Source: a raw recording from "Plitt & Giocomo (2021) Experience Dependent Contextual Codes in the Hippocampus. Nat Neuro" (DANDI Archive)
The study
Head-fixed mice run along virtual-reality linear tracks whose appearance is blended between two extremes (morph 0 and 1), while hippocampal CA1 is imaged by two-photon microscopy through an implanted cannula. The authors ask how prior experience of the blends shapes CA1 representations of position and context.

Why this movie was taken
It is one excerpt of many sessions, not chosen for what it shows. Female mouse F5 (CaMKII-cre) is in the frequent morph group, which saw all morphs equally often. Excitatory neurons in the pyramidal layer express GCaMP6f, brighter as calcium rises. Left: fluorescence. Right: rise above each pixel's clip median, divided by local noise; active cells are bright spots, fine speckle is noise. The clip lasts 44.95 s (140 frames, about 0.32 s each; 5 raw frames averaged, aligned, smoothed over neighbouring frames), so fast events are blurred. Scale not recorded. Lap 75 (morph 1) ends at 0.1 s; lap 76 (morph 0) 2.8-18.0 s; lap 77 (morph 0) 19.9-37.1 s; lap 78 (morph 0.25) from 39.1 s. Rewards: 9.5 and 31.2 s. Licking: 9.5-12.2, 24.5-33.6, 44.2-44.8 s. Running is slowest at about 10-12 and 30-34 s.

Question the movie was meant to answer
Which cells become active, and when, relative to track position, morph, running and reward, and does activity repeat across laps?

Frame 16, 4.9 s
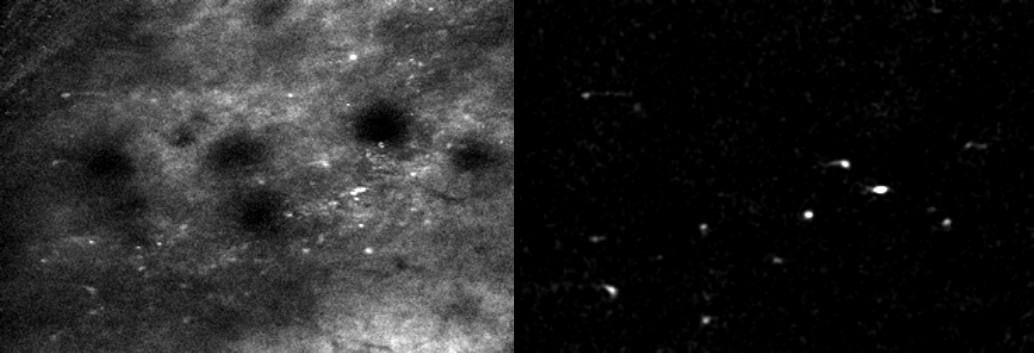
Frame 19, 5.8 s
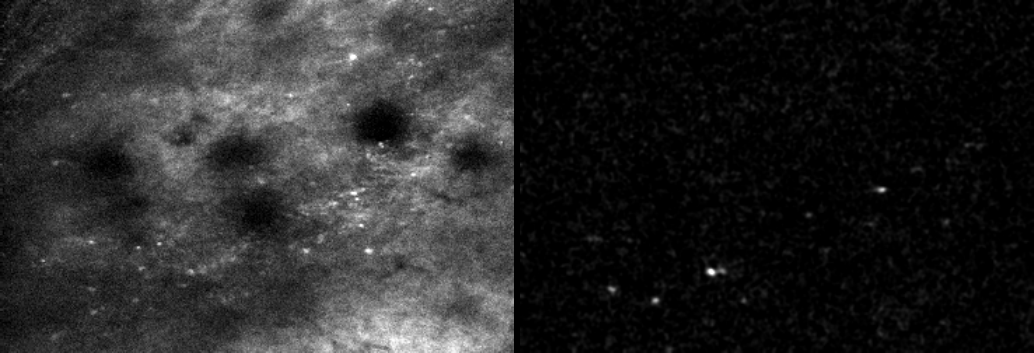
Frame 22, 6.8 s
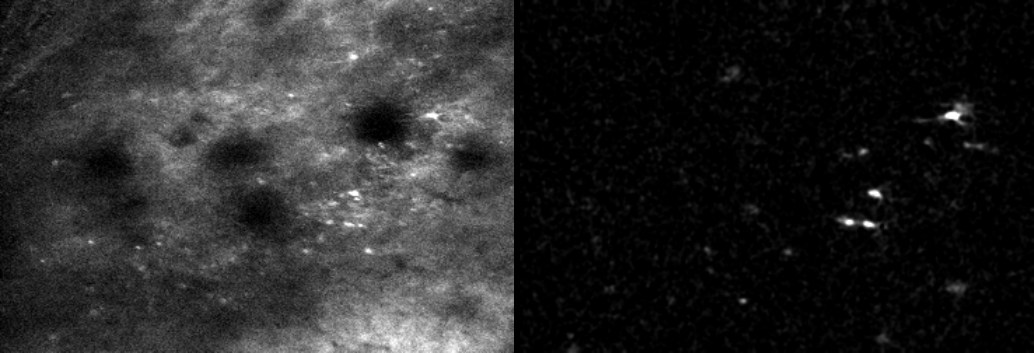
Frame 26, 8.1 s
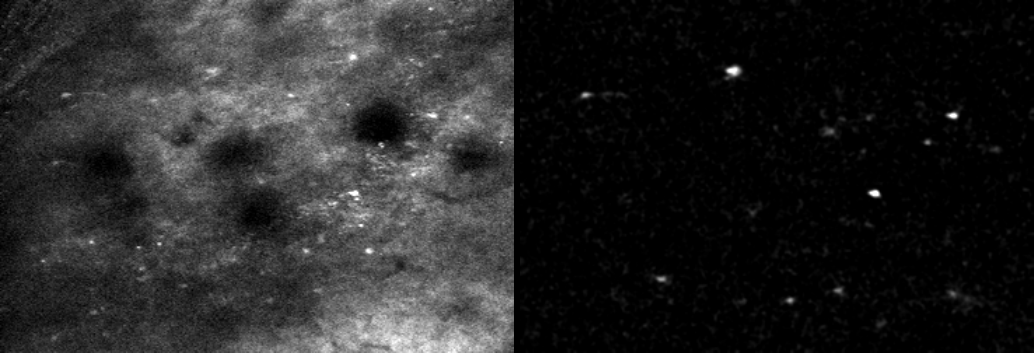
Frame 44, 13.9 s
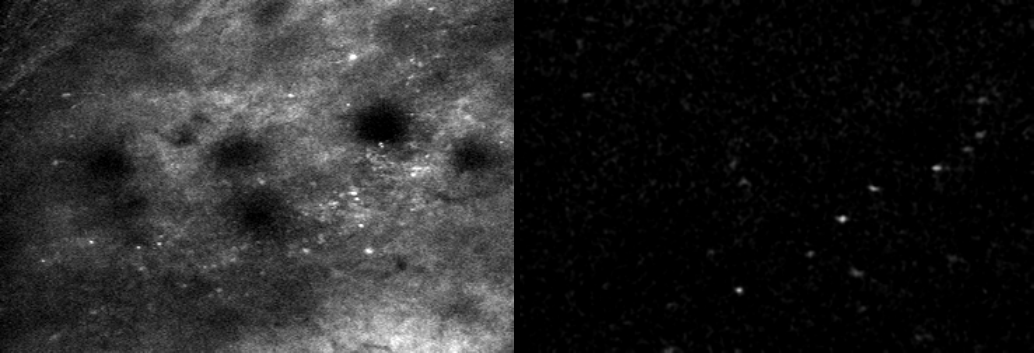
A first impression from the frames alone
One inseparable pair of signals returns early on three laps and two morphs while most of the map changes. Seen: the two spots appear together at 4.9 and 6.8 s (lap 76), 21.7-23.0 s (lap 77), in the gap at 38.5 s and through 39.1-42.4 s (lap 78), and each time they dim together. Other close pairs in this movie come apart in time. Earlier notes place the peaks near 125, 130 and 110-135 cm. Inference: this is either one cell or dendrite crossing the plane twice, or two neighbours with shared tuning across morph 0 and 0.25. It is already active before lap 78 appears, so the visible track is not needed to start it. Established: neighbouring CA1 pyramidal cells are not generally expected to share place fields, so two truly separate cells would be notable.

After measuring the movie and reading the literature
Paired spots probably belong to one place cell
Two close glowing spots in one mouse's hippocampus lit up together in all five of their clear events, including once near the same stretch of track on each of three laps; they are more likely parts of one nerve cell than two cells, but no visible link between them could be shown.

The test that would have settled this came out open. I looked for a link between the two spots. The gap between them is lit and follows their time course, but simulating two separate spots from 97 isolated spots in the same movie gives a gap as bright in all five events. A connecting process is therefore neither shown nor excluded. A z-stack, the raw frame rate and the other laps were not available.

What is seen: the spots lie 12-13 display pixels apart and share 5 of 5 clear events. Their traces correlate at 0.96-0.97, while 48 pairs at such spacing have a median of 0.02. Even in 64 quiet frames they co-fluctuate more than any of 87 other close pairs, before and after removing the local surround. Evidence on the other side: their brightness ratio ranges from 0.45 to 0.82, one outlasts the other on lap 77, and two weak bumps, near noise, appear in one spot only. I infer one neuron, at about 75%, with two co-tuned neighbours at about 15% and shared stray light or processing at about 8%.

Place: 3 of 5 events fall near 120-150 cm, one on each of three laps. No circular shift matched this and the next of 166 spots was far lower. But the pair was picked for repeating, only three laps exist, and a simpler early-map correlation gave A -0.25 between laps 76 and 77 because of an extra event at about 50 cm. The fifth event peaks 0.3 s before lap 78; a single between-lap event shows activity without the visible track on that occasion, not that the field itself needs no track. Only 4 of 89 spots active on laps 76 or 77 were active on both, though both were morph 0, so the change elsewhere cannot be credited to morph.

Could processing have made it? Five-frame averaging and 1-2-1 smoothing blur onsets and hide short lags between the spots, and 2x2 binning and enlargement can blur the gap; the excerpt limits the laps to three. They do not by themselves make two spots share events, since other close pairs stay uncorrelated and nearby spots are not doubled.

Repeat: one other movie of this mouse is the same field, but the pair falls just off its edge; the second did not match.

Print: the source paper was not available. The nearest opened paper, PMC12933062, finds no shared fields between CA1 neighbours and leaves out very close pairs; PMC10153397 describes tuned dendrites and merging of correlated regions in CA3. Nothing new remains beyond one example.

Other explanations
1. Two neighbouring cells with shared tuning: about 15%. For: two resolved peaks, gap explained by two separate spots, unequal ratio. Against: shared off-field events and quiet-frame fluctuations; other close pairs here are uncorrelated (median 0.02); no clustering in PMC12933062.
2. Shared out-of-focus light, spill or processing artefact: about 8%. For: the gap lies within spot tails; B's lower control ring correlates 0.59-0.62 with A and B; A's 13-px ring gives r up to 0.53 off the B direction in quiet frames. Against: no side peak in the autocorrelation at 12-13 px, neighbours C and N not doubled, local-ring removal leaves r = 0.61.
3. Motion or whole-field change: about 2%. Upper control ring r = 0.03-0.15 with the pair; alignment shift at most 1.2 px.
4. Separate question, repeat by chance or by time since lap start rather than place: about 20%. Circular shifts favour a repeat, but it is post hoc, over three laps. Peaks come about 3.7-4.3, 2.1 and 2.3-2.6 s after lap start, so position fits somewhat better than time, though this is not a formal test.

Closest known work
Nearest opened: PMC12933062 (passages): CA1 two-photon; fields no more similar for nearest neighbours than distant pairs; pairs closer than 15 um left out for overlap; earlier small neighbour correlations may reflect bleed-through. Same: the question of close co-tuned pairs. Differs: freely moving mice, open arenas, full sessions, known scale (ours is not recorded).
PMC10153397 (passages): CA3 soma and dendrites in head-fixed navigation; dendrites spatially tuned like soma; regions correlating above 0.9 and sharing a pixel are merged. Same: parts of neurons with place tuning. Differs: CA3; our spots meet the correlation part of that rule, but pixel sharing was not tested.
PMC12121936 (abstract only): grouping regions of the same neuron in two-photon data.
PMC4289090 and PMC2967725 were tried and not available.
Left as new: nothing beyond one further example.

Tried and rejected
Bridge as proof of one cell: withdrawn after the 97-template simulation; the earlier outer-tail estimate used few pixels and a background-subtracted tail that was negative in event 4. Matching by eye missed that rec_15970315 is the same field; registration found it, with a rotated, shifted positive control recovered at 0.99. Scan ghost: no side peak. Spot C (156,455) as third member: lap 78 only, r = 0.58-0.60. Spot D (150,476): second event only, r = 0.16-0.29. Early-map correlation gave A r = -0.25 for laps 76-77, 0.17 for 76-78 and 0.51 for 77-78, B 0.24, 0.24 and 0.81; full-track correlation for laps 76-77 gave 0.69 and 0.82. The minimum-over-laps test was chosen after the early-map test, which weakens it. Random horizontal 13-px pairs outside events: 95th percentile r 0.47, against 0.67.

